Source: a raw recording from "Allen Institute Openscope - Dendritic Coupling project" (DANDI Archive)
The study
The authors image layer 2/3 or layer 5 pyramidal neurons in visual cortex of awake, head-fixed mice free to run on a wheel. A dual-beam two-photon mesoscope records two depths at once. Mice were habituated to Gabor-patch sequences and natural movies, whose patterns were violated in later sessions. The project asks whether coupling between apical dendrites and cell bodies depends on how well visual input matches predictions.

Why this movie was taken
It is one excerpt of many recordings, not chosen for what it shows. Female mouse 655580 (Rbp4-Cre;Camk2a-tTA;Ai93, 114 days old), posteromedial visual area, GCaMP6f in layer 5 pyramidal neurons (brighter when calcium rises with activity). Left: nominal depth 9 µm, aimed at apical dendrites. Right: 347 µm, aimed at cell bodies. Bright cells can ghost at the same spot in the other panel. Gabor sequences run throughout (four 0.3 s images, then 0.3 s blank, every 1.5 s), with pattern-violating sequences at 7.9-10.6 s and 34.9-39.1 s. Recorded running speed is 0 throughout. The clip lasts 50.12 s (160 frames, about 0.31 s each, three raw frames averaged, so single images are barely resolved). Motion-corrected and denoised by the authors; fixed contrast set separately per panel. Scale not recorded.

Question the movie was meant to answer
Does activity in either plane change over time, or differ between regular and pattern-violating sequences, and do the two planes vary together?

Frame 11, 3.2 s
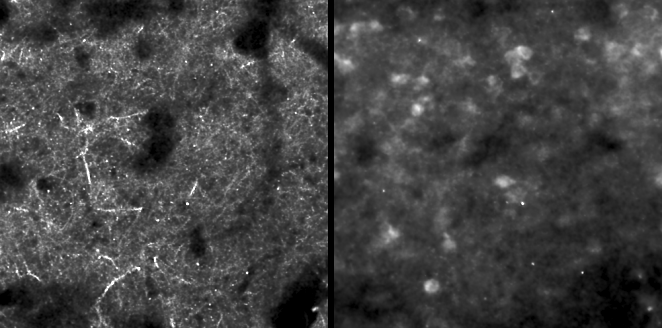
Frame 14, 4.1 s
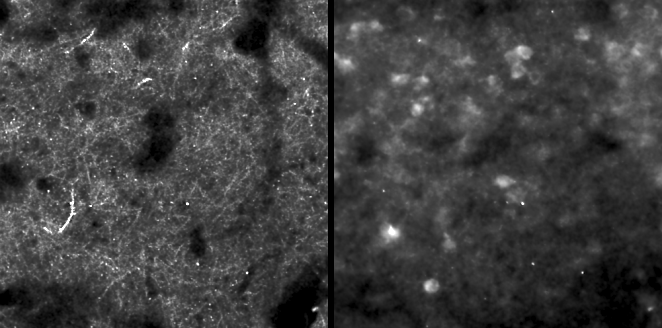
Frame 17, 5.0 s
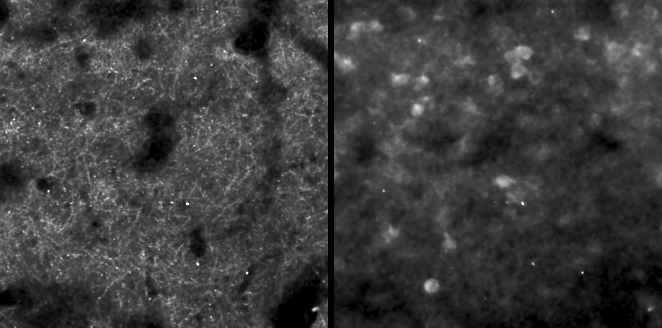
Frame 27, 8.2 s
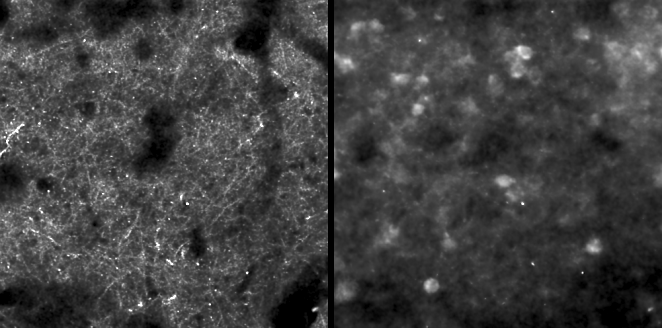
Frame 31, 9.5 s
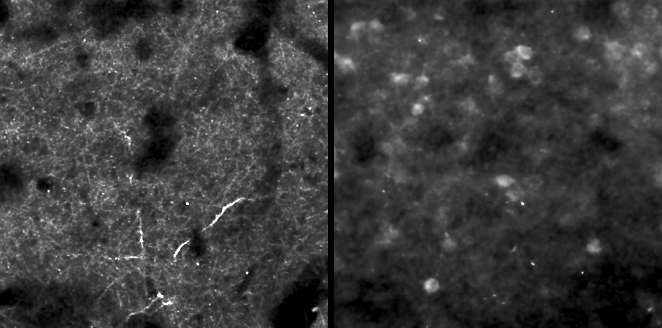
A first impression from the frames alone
The triangular soma's flares cluster at one phase of the 1.5 s Gabor sequence. The notes treat this cell's flares as irregular. The two block onsets (7.9 and 34.9 s) are 27.0 s, or 18 sequence periods, apart, so a constant sequence clock can be inferred. Against it, the flares noted at 2.5, 4.1, 11.7, 13.2, 18.0, 19.2, 22.7, 26.8, 32.5, 35.6, 37.2, 43.5 and 49.8 s fall about 0.6, 0.7, 0.8, 0.8, 1.1, 0.8, 1.3, 0.9, 0.6, 0.7, 0.8, 1.1 and 1.4 s after sequence onset. Nine of 13 lie at 0.6-0.9 s, around the third image; uniform timing would put about three or four there. Three successive pairs (2.5/4.1, 11.7/13.2, 35.6/37.2 s) are one period apart. Seen: the flares. Inferred: unreliable, image-selective drive that fires the cell in only some sequences, perhaps gated by internal state. It would also explain why the flares at 35.6 and 37.2 s are not violation responses. Caveats: the test is post hoc, frames are 0.3 s, onsets and peaks are mixed, and using the 19.9 s peak instead of the 19.2 s onset weakens the clustering.

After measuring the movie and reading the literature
One neuron fires in time with repeating pictures
One deep-layer visual neuron that seemed to fire irregularly fires mostly at one moment of a repeating 1.5 s picture sequence, in somewhat under half of the repeats, and in a recording five days earlier it did so even more strictly but at a different moment.

A triangular layer 5 cell body in the posteromedial visual area flares about 15 times in 50 s. By eye the flares look irregular. The first reader suspected that they keep to one part of the 1.5 s picture sequence.

They do. Timed by rises rather than peaks, 12 of 15 fall 0.57-0.73 s after sequence onset and 3 fall at 1.24-1.41 s. In this clip alone the evidence is moderate: p runs from 0.0004 to 0.053 with event threshold and is weaker under a conservative interval shuffle. Random spiking passed through the same frame averaging and detector matches it in 0.9% of runs. The cell was also singled out after the fact.

The decisive test is another recording. The same soma is visible in the same mouse five days earlier. There, 15 of 15 rises fall within a quarter second of the cycle, vector strength is 0.95, and the best period is 1.499 s. During natural movies the cell shows no 1.5 s lock, though with only 4 events. Over active spots in the two natural-movie clips the test gives 6 of 98 below 0.05, as chance predicts. Screen light is not seen, crosstalk is weak, and averaging does not produce the lock. The authors' denoising could not be checked without raw data.

So stimulus timing is seen, in one cell and two sessions. Cause is untested, because no image or orientation log comes with the clips. Allowing for delays, the drive falls near the start of the third image, as the reader proposed, with the second still possible. 'Gating by internal state' is not needed: in the predecessor experiment each repeat takes one of four orientations, so a tuned cell should skip repeats. Yet this cell responds in 14-15 of about 33 cycles, more than sharp tuning predicts. Response size did not follow activity elsewhere. Responses are not significantly commoner in violation cycles (3 of 5 versus 10 of 28; 4 of 7 versus 10 of 26), but the test is small.

The preferred moment differs between days, 1.46 s then 0.69 s (p = 0.00005). Daily redrawn Gabor layouts, stated for the predecessor, would explain this simply, although the earlier phase falls in or near the blank. The record does not say whether 'fixed' means the same layout each day. If it does, this would be genuine re-timing; I give that 12%.

No paper on this dataset was found. Sequence-responsive single cells are already described in V1 (PMC10192216, opened). This is a sound, ordinary finding: a visual neuron answering, on some repeats, its part of a repeating stimulus.

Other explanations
1. Chance or selection of one cell: about 2%. For: main-clip p spans 0.0004 to 0.053, or up to 0.36 under the interval shuffle; 0 of the 2 other eligible deep-plane spots in the main clip lock (p 0.30, 0.55). Against: the second session at p = 0.00005 at all five thresholds.
2. Artefact of display, motion, averaging or crosstalk: about 1%. Frame averaging at 0.315 s does not divide 1.5 s and does not create the lock in simulation. The authors' denoising could not be tested without raw data, but has no access to stimulus phase. Phase differs between sessions and no whole-panel 1.5 s signal exceeds that at other periods.
3. Internal-state gating: about 25%, as contributor. Response size per cycle did not follow three activity measures (rho 0.16, -0.07, -0.15; p 0.37-0.69), but that test had no positive control, and pupil is unavailable. Responses do come in runs and gaps.
4. Violation response: unlikely (about 5%) but weakly tested. Responses above 0.3 in 3 of 5 violation versus 10 of 28 regular cycles (p = 0.36), and 4 of 7 versus 10 of 26 in the earlier session (p = 0.42). The direction mildly favours violations, so a modest boost is not excluded; it cannot explain the timing, which is shared with regular cycles.
5. Intrinsic 1.5 s rhythm: about 1%. The natural-movie clip lacks it, though with 4 events and a running mouse.

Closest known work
Nearest: PMC10192216 (opened, passages only; Sci Data 2023). Same: 1.5 s A-B-C-D-gray Gabor sequences, layer 5 somata and apical dendrites, sequence-responsive single ROIs (caption only). It says positions and sizes are resampled between days and one of four mean orientations is drawn per repeat. Differs: V1, single plane, other mice. What is left as new: one PM cell, and its different preferred moment in two sessions.
PMC10860604 (opened, passages only; J Neurosci 2024). Same stimulus family, cells tracked over three sessions. Passages read concern selectivity for violating versus matching images, not preferred sequence position.
PMC11499870, PMC8397766 (not opened; abstracts): tuning drift in V1 across days or weeks, other stimuli.
PMC10849505 (not opened; abstract): L2/3 V1 activity timed to learned sequences and omissions; other layer, area and paradigm.

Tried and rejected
Evidence against or null, all reported: strict-threshold p = 0.053; interval-shuffle p 0.06-0.36; 0.75 s fold beats 1.5 s in the main clip; activity gating null.
My first draft favoured the second image by subtracting indicator lag; simulation showed that this rise estimate needs no such subtraction, so I withdrew it.
Population lock in the main clip: 0 of 3 eligible deep-plane spots at p < 0.05 under the strict threshold; one four-event cell at p = 0.02 is too sparse. Dendrite spots: 5 of 35 at p < 0.05, 4 of them at similar phases, probably not independent.
Earlier session: 5 of 6 deep-plane spots lock under one threshold, but with another only the target and (x43, y23; R 0.70, p 0.0005) have both many events and clear significance; the two traces correlate 0.45.
Soma identity by activity map is less specific (0.97 versus 0.91 elsewhere) than by mean image.
Unexplained side finding: in the natural-movie clip the target fires 5.44-5.55 s after onset in 4 of 5 showings, both 'Touch of Evil' and both 'worms' but not 'flower'. A second cell has four events at 5.5-5.8 s. Same-movie and different-movie correlations across spots were alike (0.12, 0.11), so film content, elapsed time and label error were not separated.

